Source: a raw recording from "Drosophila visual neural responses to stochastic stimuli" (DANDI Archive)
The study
The authors manipulate ion channel expression in single cell types of the fly's motion-detection circuit and ask how the timing of excitatory and inhibitory inputs relates to the speed tuning of the direction-selective T4 (light-edge) and T5 (dark-edge) cells.

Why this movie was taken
It is one of many recordings collected to compare T4/T5 responses across genotypes; it was not chosen for what it shows. By its label (T4T5_GC6f_SloRNAi), this female is a genetic control carrying the slo RNAi transgene with no target cell type. The optic lobe of a living fly is imaged (930 nm excitation); T4 and T5 express GCaMP6f, brighter as calcium rises. Left: fluorescence, fixed contrast. Right: dF/F against each pixel's 25th percentile in this clip, black -54.7% to white +462.3%, dim pixels damped. 195 frames, 0 to 59.69 s, each averaging 4 raw frames (raw frames 1-780 of 12762; 13 Hz assumed, though a series header says 3 Hz). Visual stimuli were used in the session, but what was shown during this clip is not stored. Scale unknown; orientation may be rotated or mirrored. Motion correction can leave jumps and black margins; 20 raw frames were moved back. Horizontal stripes or uniform flicker are probably stray stimulus light.

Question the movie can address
Does T4/T5 calcium change during this minute, and if so where and when?

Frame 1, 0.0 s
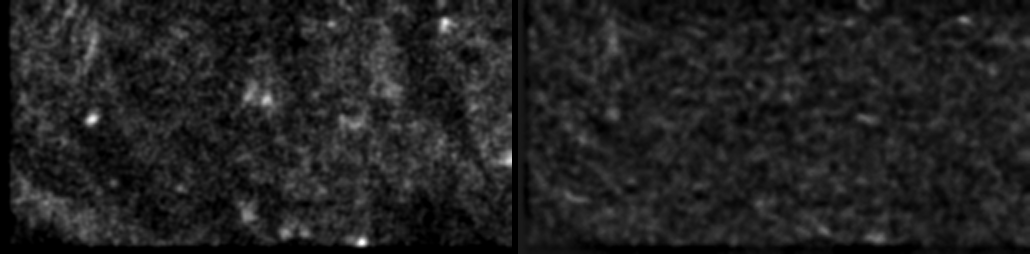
T4 and T5 neurons, the fly's first strongly direction-selective cells, are resting at low calcium as the clip opens. Their GCaMP6f signal is dim and grainy, and dF/F is nearly flat, with no patch or band of neuropil standing out. A few compact spots are bright in raw fluorescence but mostly inconspicuous in dF/F, so they are probably persistently bright structures, such as indicator-rich neurites or autofluorescent tissue, rather than active cells.

From other work, T4 dendrites in the medulla combine inputs reporting light edges, and T5 dendrites in the lobula do the same for dark edges. Excitation and inhibition arriving with different delays from neighbouring points in visual space make each cell favour one direction. Four subtypes send axons to separate lobula plate layers, one per cardinal direction, so motion can raise calcium in one layer or in a local retinotopic patch. This plane cannot yet be assigned to a particular neuropil.

The study alters ion channels to shift input timing and thus speed tuning. Slo is a calcium-activated potassium channel that helps repolarize neurons; without a target cell type, this control should retain normal Slo. The minute ahead tests where and when calcium departs from this quiet state, although stimulus timing is unknown.

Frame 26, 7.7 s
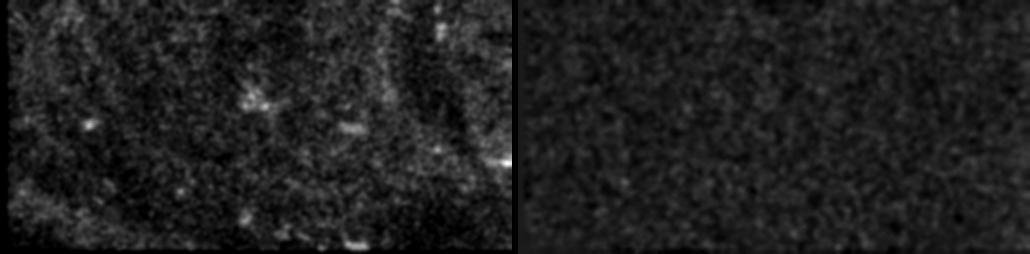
T4 and T5 cells go through one weak, local response and then settle near resting calcium. From 0.6 to 1.5 s a short, bent process and the neuropil around it brighten, by about 75% and 40% over the rest of the field at most. By 1.8 s both are back at baseline, and the field then stays flat and grainy through 7.7 s.

A brief calcium rise in a few neighbouring terminals or dendrites fits this, since GCaMP6f signals usually fade within about a second once calcium is cleared. The rise spans four successive samples while the landmarks elsewhere stay sharp and in place, so a focus shift explains it poorly. It is small, but I read it as a real response.

The whole field also starts slightly raised and sinks over the first three to four seconds, and fine processes toward the upper border are faintly raised at 0.3 s. The clip therefore probably opens on the tail of an earlier response. The compact spots stay bright without a sustained dF/F rise, supporting the view that they are persistently bright structures. The later quiet suggests little effective motion drive in this plane, though the stimulus is unknown.

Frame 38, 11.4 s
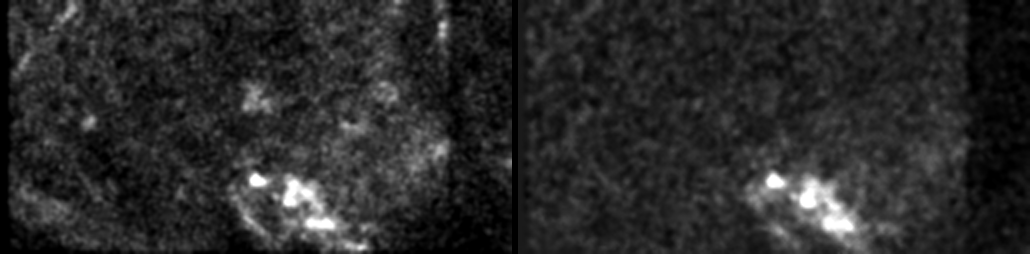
T4/T5 processes leave their quiet state, and the calcium rise appears in different places in turn. From 9.2 s several thin neurites and a rounded patch of neuropil in a lower corner of the field brighten together in raw fluorescence and dF/F. They peak at about 9.8 to 10.2 s and have mostly faded by 10.8 s. As they peak, a short bar of neuropil at the lower border starts to rise; it is strongest at 11.1 s, and by 11.4 s a cluster of compact, terminal- or dendrite-like spots just inward of it is very bright.

The landmarks hold their place, and each group rises and falls over several samples, so drift and focus explain the order poorly. A moving edge crossing the retinotopic map, or successive stimuli favouring different subtypes, could produce it. At 11.4 s a dim margin shows that some averaged frames were shifted, but the landmarks are still where they were, so the cluster's position can be trusted.

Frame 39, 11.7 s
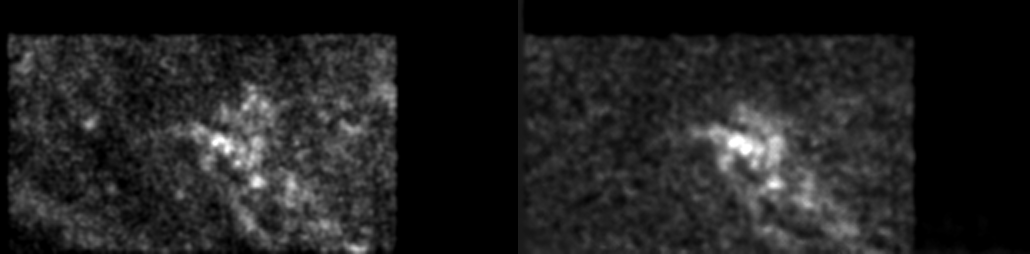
The calcium rise in T4/T5 processes shifts to neighbouring neuropil within one sample. The terminal- or dendrite-like spots near the lower border have dimmed sharply. One persists more weakly at the cluster's inner end, while new bright spots and a diffuse halo appear farther inward, reaching the central patch, which also brightens.

Large margins show that these raw frames were shifted, but the compact spots and the faint band at the far side keep their places, so a simple whole-field displacement cannot explain the advance. A residual alignment error or focus change could still distort it.

The likeliest reading is that neighbouring cells are recruited in turn, as expected if an edge crosses the retinotopic map, although the stimulus is unknown. Excitation would be ending in the first cells as it begins in the next. Their dimming within about 0.3 s is fast but plausible for GCaMP6f, and suggests brief rather than sustained calcium entry. This strengthens the idea of a travelling response without establishing its direction in visual space.

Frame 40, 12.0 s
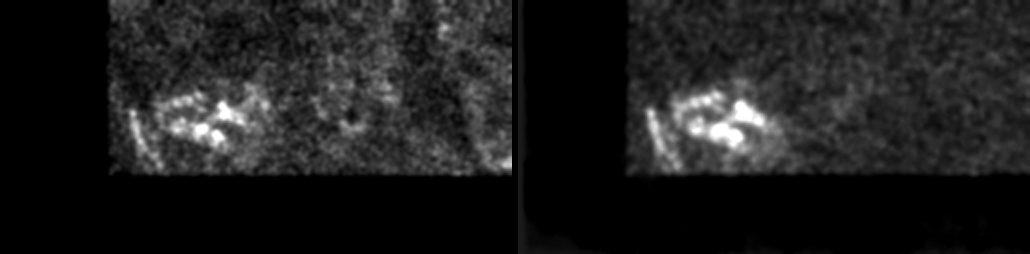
T4/T5 activity moves on across the tissue, as calcium rises in new processes at 12.0 s. Discrete, bouton- or dendrite-like spots now form a rough ring beside a thin, straight neurite, farther inward and toward the upper border than the more diffuse patch and scattered spots of 11.7 s. They are bright in raw fluorescence as well as dF/F, so these processes carry high calcium.

The black margins have jumped to the opposite sides, but the bent process and the compact landmarks on the far side lie where they did before. The images are therefore in register, and the cluster's advance is not an alignment error. The margins only hide tissue at the near side and along the lower border, so activity there would be missed.

Neighbouring cells recruited in turn fits best, with brief calcium entry in each. This strengthens the travelling reading from 11.7 s, without showing its direction in visual space.

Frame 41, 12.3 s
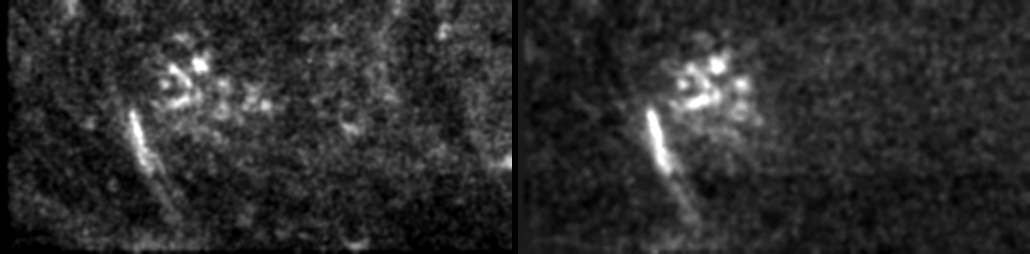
T4/T5 activity keeps passing to new processes at 12.3 s. The straight neurite is near its brightest, in raw fluorescence as well as dF/F, and can be followed farther. The strongest spots of the 12.0 s ring have faded, and a looser group of bouton- or dendrite-like spots now shines farther toward the upper border, beyond the neurite's near end, with a weak halo where the ring was.

Nearly the whole field is visible again, and several compact landmarks lie where they did at 12.0 s. A rigid shift of the whole plane would have carried the neurite along with the spots, so it cannot explain the rearrangement.

Neighbouring cells are probably recruited as others clear calcium, in the same direction through the tissue as over the previous second. The neurite is active together with the cluster, so the two may be parts of the same columnar cells, though this plane cannot show a connection.

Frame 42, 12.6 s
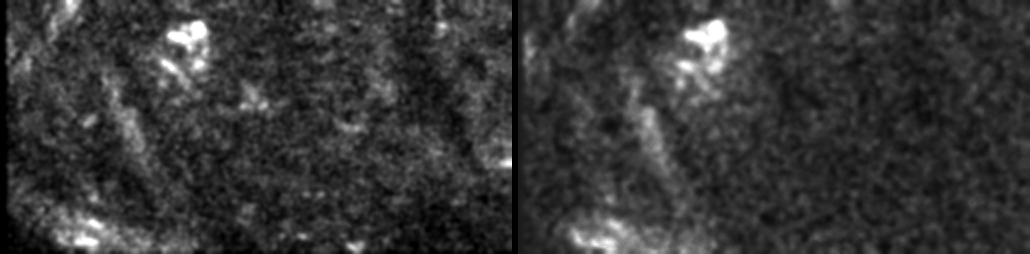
T4/T5 processes still carry high calcium at 12.6 s, and the strongest signal has moved on again. The loose group of bouton- or dendrite-like spots has given way to a tighter, branched cluster closer to the upper border, while its outlying spots have faded. A patch of neuropil near the lower border has brightened too, in raw fluorescence as well as dF/F, so a second site has joined.

The straight neurite has lost much of its brightness, and signal now spreads from it toward its outer side, so that it looks broader. Calcium falling in one axon while it rises in a close parallel neighbour would look like this. Compact landmarks across the field stay put and stay about as sharp as before, so a change of depth of the whole plane is unlikely; a small local one could still add to the blur.

Cells at both sites and along the neurites therefore seem to be recruited in step, as expected if one moving stimulus crosses the receptive fields of neighbouring columns.

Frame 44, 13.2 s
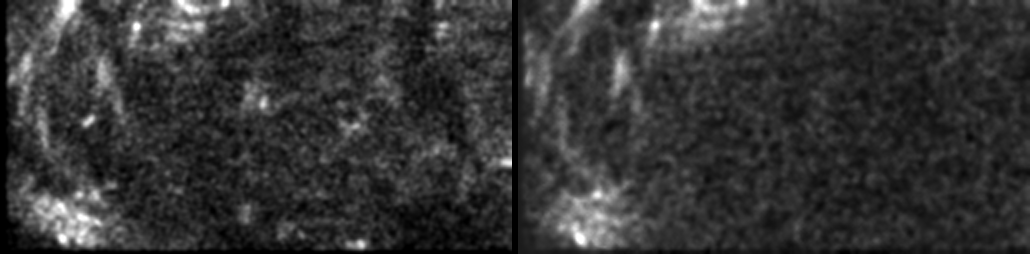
T4/T5 activity moves on to neighbouring processes at two sites. The compact cluster of 12.6 s gives way at 12.9 s to bright spots farther toward the upper border. By 13.2 s those have mostly faded, leaving a remnant at the edge of the field. The patch near the lower border spreads and peaks at 12.9 s, then dims. Signal along the straight neurite also steps sideways into thinner segments nearly parallel to it, while thin processes near the adjacent side brighten.

Compact landmarks elsewhere hold still and keep their sharpness, so neither whole-field displacement nor a general focus change is the cause. Parallel axons recruited in turn, with dendrites and terminals at the two sites, would fit T4/T5 anatomy, but that is a guess. A travelling response is the likeliest reading: over about two seconds the main cluster has crossed from the lower border to the upper one. Its direction in visual space is unknown.

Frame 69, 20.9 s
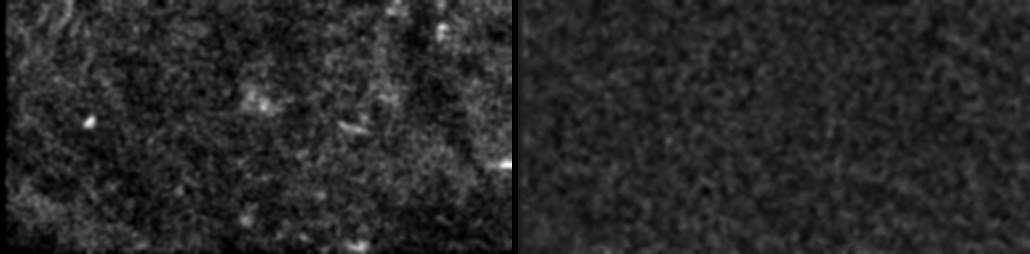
T4 and T5 processes return to resting calcium, ending a burst of activity that began at 9.2 s. The lower neuropil patch and the thin neurites beside it, still strong at 13.2 s, are close to baseline by 14.5 s. Only a few fine processes at the upper border remain raised then; they too have faded by 15.7 s, and no local response follows through 20.9 s. Compact landmarks persist, so falling calcium explains the loss better than a focus change, at a pace consistent with GCaMP6f decay.

The whole field, however, stays brighter than before the burst. The added signal is about the same in the darkest and the brightest tissue, whereas calcium would add most where indicator is plentiful. It is therefore probably stray light from a stimulus screen that became brighter during the burst and stayed so.

This hints at the drive: a light edge crossed these cells' receptive fields and left a bright screen behind. In other work T4 prefers moving light edges and T5 dark ones (PMC7069908), so T4 was probably the main responder. With no edge left, calcium entry stops.

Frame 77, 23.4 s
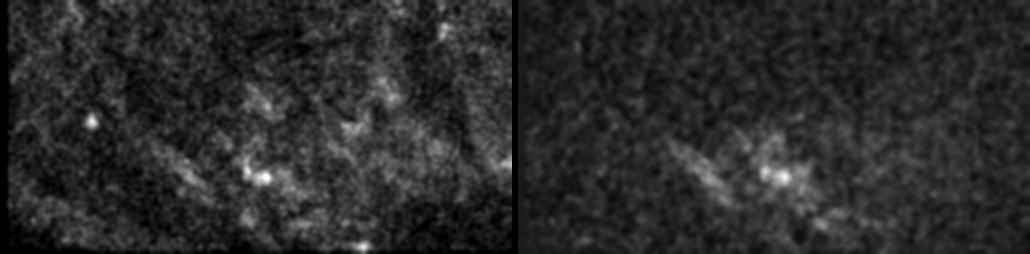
T4 and T5 processes begin a second burst of activity after roughly seven seconds near resting calcium. No process responds through 22.8 s. At 23.1 s weak rises appear in spots near the lower border, in a patch toward the adjacent side and in a faint strip of neuropil. By 23.4 s the first two have largely faded, while two bouton- or dendrite-like spots with a diffuse halo light up farther inward, alongside a separate elongated band near the earlier strip.

The field-wide glow had already begun to sink from about 21.5 s, so the screen was probably darkening before these cells responded. A dark edge that needs a second or two to reach their receptive fields would do both, and would favour T5.

The compact landmarks and central patch hold their places and sharpness, so displacement is unlikely. Activity again starts near the lower border and appears farther inward within about 0.3 s, as at 11.4 to 11.7 s, which supports sequential recruitment. The band and cluster could be separate layers or dendrites and terminals, but that is a guess.

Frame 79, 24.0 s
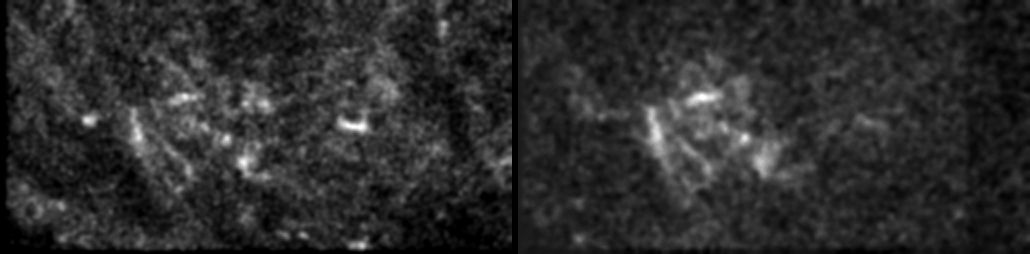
T4/T5 processes reach the peak of the second burst at 23.7 s, and by 24.0 s the activity has passed to their neighbours. The elongated band resolves into a bright, curved neurite as the inner cluster grows much stronger; both then dim. Signal rises instead in a steeper neurite just to the outer side, and in a short process farther toward the upper border. The first neurite stays visible as a thin line in its old place while dimming, so falling calcium is likelier than its leaving the plane.

This order, lower border, inward, then upper and sideways, resembles 11.4 to 13.2 s, which strengthens sequential recruitment, probably by a repeated moving stimulus.

The bent process on the far side, the one raised from 0.6 to 1.5 s, also responds: it reaches nearly three times its resting brightness at 23.7 s, the neuropil around it rises too, and both fall back by 24.0 to 24.3 s. It is usually visible, but it belongs to or adjoins responsive cells. Some raw frames at 23.7 s were shifted, yet landmarks keep their places, so the pattern is reliable inside the margins.

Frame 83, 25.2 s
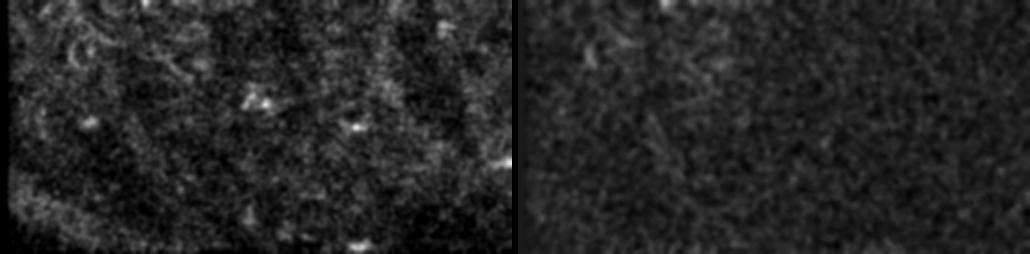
T4 and T5 processes wind down the main phase of the second burst, and the last activity lies toward the upper border. By 24.3 s the inner cluster has almost gone and the steep neurite is only a faint trace. A diffuse, probably fine-branched patch of neuropil brightens beyond them, breaks into thin branches at 24.6 s and fades by 25.2 s. Only a spot at the upper border and a few curved processes near it then remain slightly raised.

The first burst also ended with upper processes, so the repeated order supports recruitment passing across neighbouring cells, with calcium being cleared behind it. The field-wide glow keeps falling meanwhile, the opposite of the first burst, as a dark edge filling the screen would cause.

The neurite complicates this: it nearly vanishes at 24.6 s, partly returns at 24.9 s and fades again. A compact landmark is also blurred at 24.6 s, so a brief, small depth change probably hid the neurite, although renewed calcium entry in it or in a close neighbour is possible.

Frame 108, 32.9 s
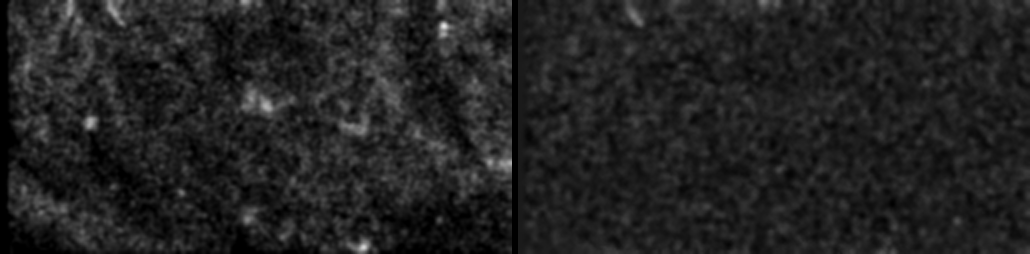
T4 and T5 processes give a late local response that ends the second burst, then rest, and one or two may be leaving rest again at 32.9 s. A curved process near the upper border, only slightly raised at 25.2 s, is strongest at 25.5 to 25.8 s, with a fainter limb beside it and weak signal toward the adjacent side and the lower corner. It is already fading at 26.5 s. These are the sites that opened the first burst at 9.2 to 10.5 s, so a few cells here probably see a part of visual space that the second stimulus reached last.

By 27.1 to 27.7 s these rises are gone, and no process responds through 32.6 s. The field-wide glow is back at its level before the first burst, so the screen is probably dark again. Compact landmarks and the central patch persist, so quiet cells explain this better than loss of the plane.

At 32.9 s a short process at the upper border brightens in raw fluorescence and dF/F, with a weaker spot nearby. This may start a third response, but a single sample cannot exclude a small movement bringing these processes into view.

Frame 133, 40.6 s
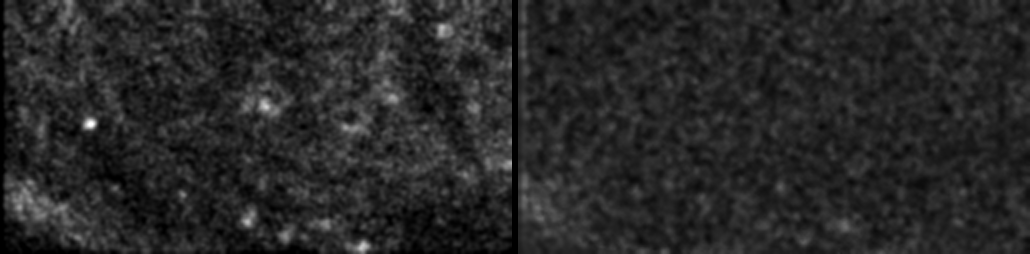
T4 and T5 processes go through a third burst, whose start was the weak rise at 32.9 s, and are nearly back at resting calcium by 40.6 s. At 33.2 to 33.5 s a dendrite- or bouton-like cluster at the upper border, a straight neurite and a patch at the lower border light up together. The cluster's activity then moves down the field, through the central patch at 34.2 to 34.5 s to thin branches near the lower border by 34.8 to 35.1 s, while signal steps inward between parallel neurites. A short bar at the lower border follows, strongest at 35.7 s.

The side responds last: a curved upper process from 36.3 s, then neuropil in the lower corner, which peaks at 37.8 s and stays above half its peak from 37.2 to 39.4 s. That outlives its response at 9.2 to 10.5 s, suggesting prolonged excitation, or many cells recruited in turn.

Landmarks hold their places. The first burst visited corner, bar, centre and upper border in that order, so this one reverses it, as motion in the opposite direction across the retinotopic map would. The field-wide glow rises again with the burst, so the edge was probably light, favouring T4.

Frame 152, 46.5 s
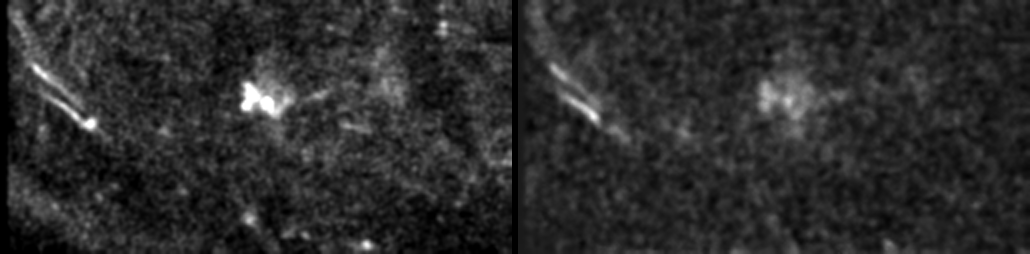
T4 and T5 processes rest for about four seconds, then begin a fourth burst. The lower corner's residual calcium has cleared by 41.5 s, and no process responds through 44.6 s. At 45.2 s a spot at the upper border brightens, joined at 45.5 s by curved processes toward the adjacent side. By 46.2 to 46.5 s these have faded, while a bouton- or dendrite-like cluster with a diffuse halo lights up at the central patch, together with two nearly parallel neurites at the side.

Compact landmarks hold their places and sharpness, so drift or refocusing is unlikely. The central patch, which also took part in the earlier bursts, is therefore not simply persistently bright, as I first suggested for such spots: it contains or adjoins responsive processes.

Activity here starts at the upper border and then appears farther inward, as at 32.9 to 34.5 s, the reverse of the first two bursts. Motion in the opposite direction across the retinotopic map would do this. The field-wide glow is sinking again, as in the second burst, so the edge was probably dark, favouring T5.

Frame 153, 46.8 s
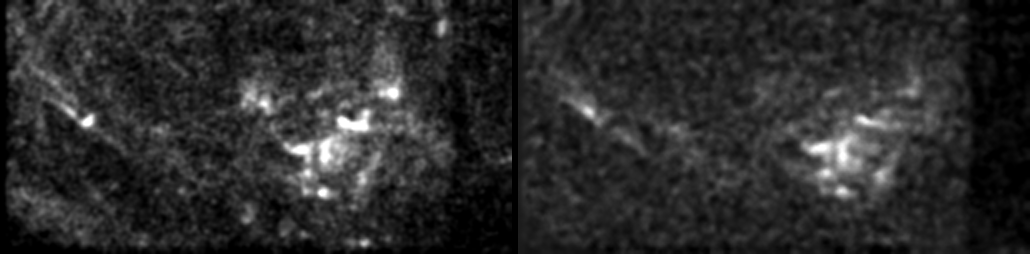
T4/T5 activity spreads to a second, larger group of processes as the first fades. The central patch, the strongest site at 46.5 s, has dropped to roughly two thirds of that dF/F rise but stays visible in place in raw fluorescence, so its calcium is clearing rather than the patch leaving the plane. Toward the lower border, branched, bouton- or dendrite-like processes now shine amid a diffuse halo where dF/F was nearly flat 0.3 s earlier. The bent process that responded at 23.7 s is part of this group and again reaches nearly three times its resting level. Of the two side neurites, one has nearly faded, while the other stays raised at its inner end, with a faint segment beyond.

The central patch and landmarks keep their places, so displacement does not explain the new cluster. A dark margin shows that some averaged raw frames were shifted, which may hide activity at the far side but does not move the cluster.

The sequence from upper border to centre to below continues, strengthening the reversed order suggested at 46.5 s. Neighbouring cells recruited by motion in the opposite direction would fit.

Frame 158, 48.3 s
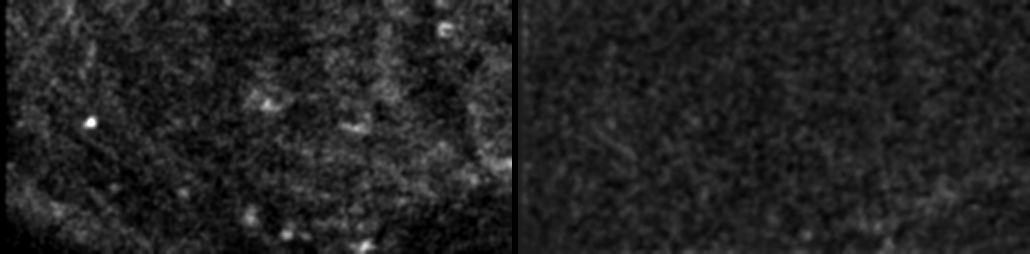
T4 and T5 processes finish the rapid phase of the fourth burst, and the calcium signal passes toward the lower border before dying out. The branched cluster of 46.8 s opens by 47.1 s into a looser, ring-like group reaching farther down. By 47.4 s most of this has faded, leaving a compact spot and weak halo nearer the border, which dim at 47.7 s and are almost gone by 48.3 s. Along the side, signal steps in parallel from the bright neurite to fainter segments farther inward and down, then fades.

The shifted margin is gone from 47.1 s, and compact landmarks and the central patch hold their places, so alignment cannot produce this progression. It firms up the order upper border, centre, lower border, opposite to the first two bursts. Recruitment across the retinotopic map, with brief calcium entry and quick clearance behind it, fits best, probably driven by motion in the reverse direction. The cluster's loss within 0.3 s is abrupt, so a local focus change may contribute, and the stimulus remains unknown.

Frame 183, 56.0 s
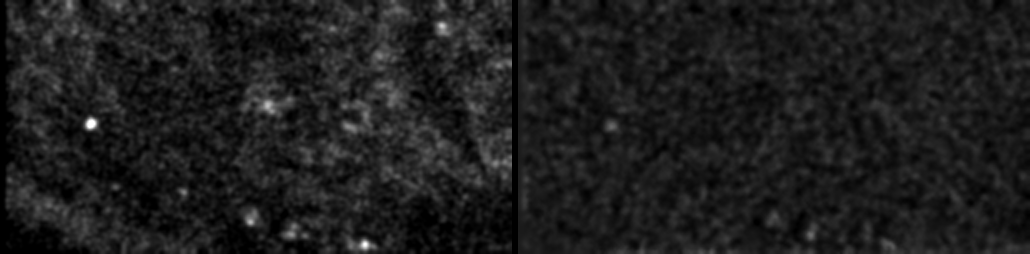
T4 and T5 processes finish clearing the fourth burst and stay near resting calcium. The weak haze toward the lower border and the faint thin neurite near the bright compact spot, both still slightly raised in dF/F at 48.3 s, are gone by 49.5 s, and no neurite or patch of neuropil responds through 56.0 s.

The central patch and compact landmarks remain visible in raw fluorescence, so the plane is retained and the silence probably reflects cells without effective motion drive. Calcium entry has stopped and no delayed rebound is seen.

The field-wide glow has also sunk to its low level, as after the second burst, so the screen is probably dark. Quiet follows bright and dark states alike: these cells respond while light is changing across their receptive fields, not to the steady level.

The compact spot and a few spots near the lower border show small dF/F rises at 54.8 and 56.0 s. These sit on structures that are usually bright, where slight movement or refocusing can produce such a change, so I do not count them as a fifth burst.

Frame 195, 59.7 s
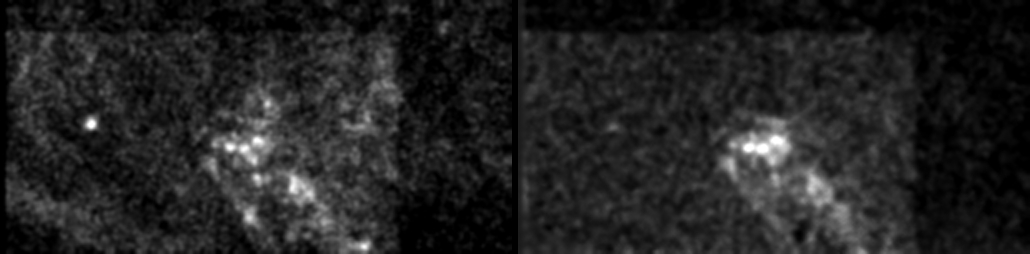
T4 and T5 processes rest until about 57.2 s, then begin a fifth burst that is still strong when the clip ends. From 57.5 to 58.2 s neuropil in a lower corner, a short process and curved upper processes along that side brighten together. They fade after 58.5 s as a short bar at the lower border rises; it shines at 59.1 s. At 59.4 s a bouton- or dendrite-like cluster just inward of it is very bright, and by 59.7 s the activity has moved farther inward, with a diffuse halo reaching back toward the border.

This is the order of the first burst, corner, bar, then cluster moving inward, 48 s later, and the field-wide glow is rising again, so the same light edge was probably shown again. Margins at 59.7 s show shifted frames, but landmarks keep their places.

Calcium therefore changes in five bursts starting roughly 10 to 14 s apart, moving between neighbouring groups. Three other control flies from this study burst in the same order, within about two seconds of these times and with matching changes in glow, so the drive is a programmed stimulus rather than spontaneous activity. Without stimulus records, direction selectivity cannot be tested.

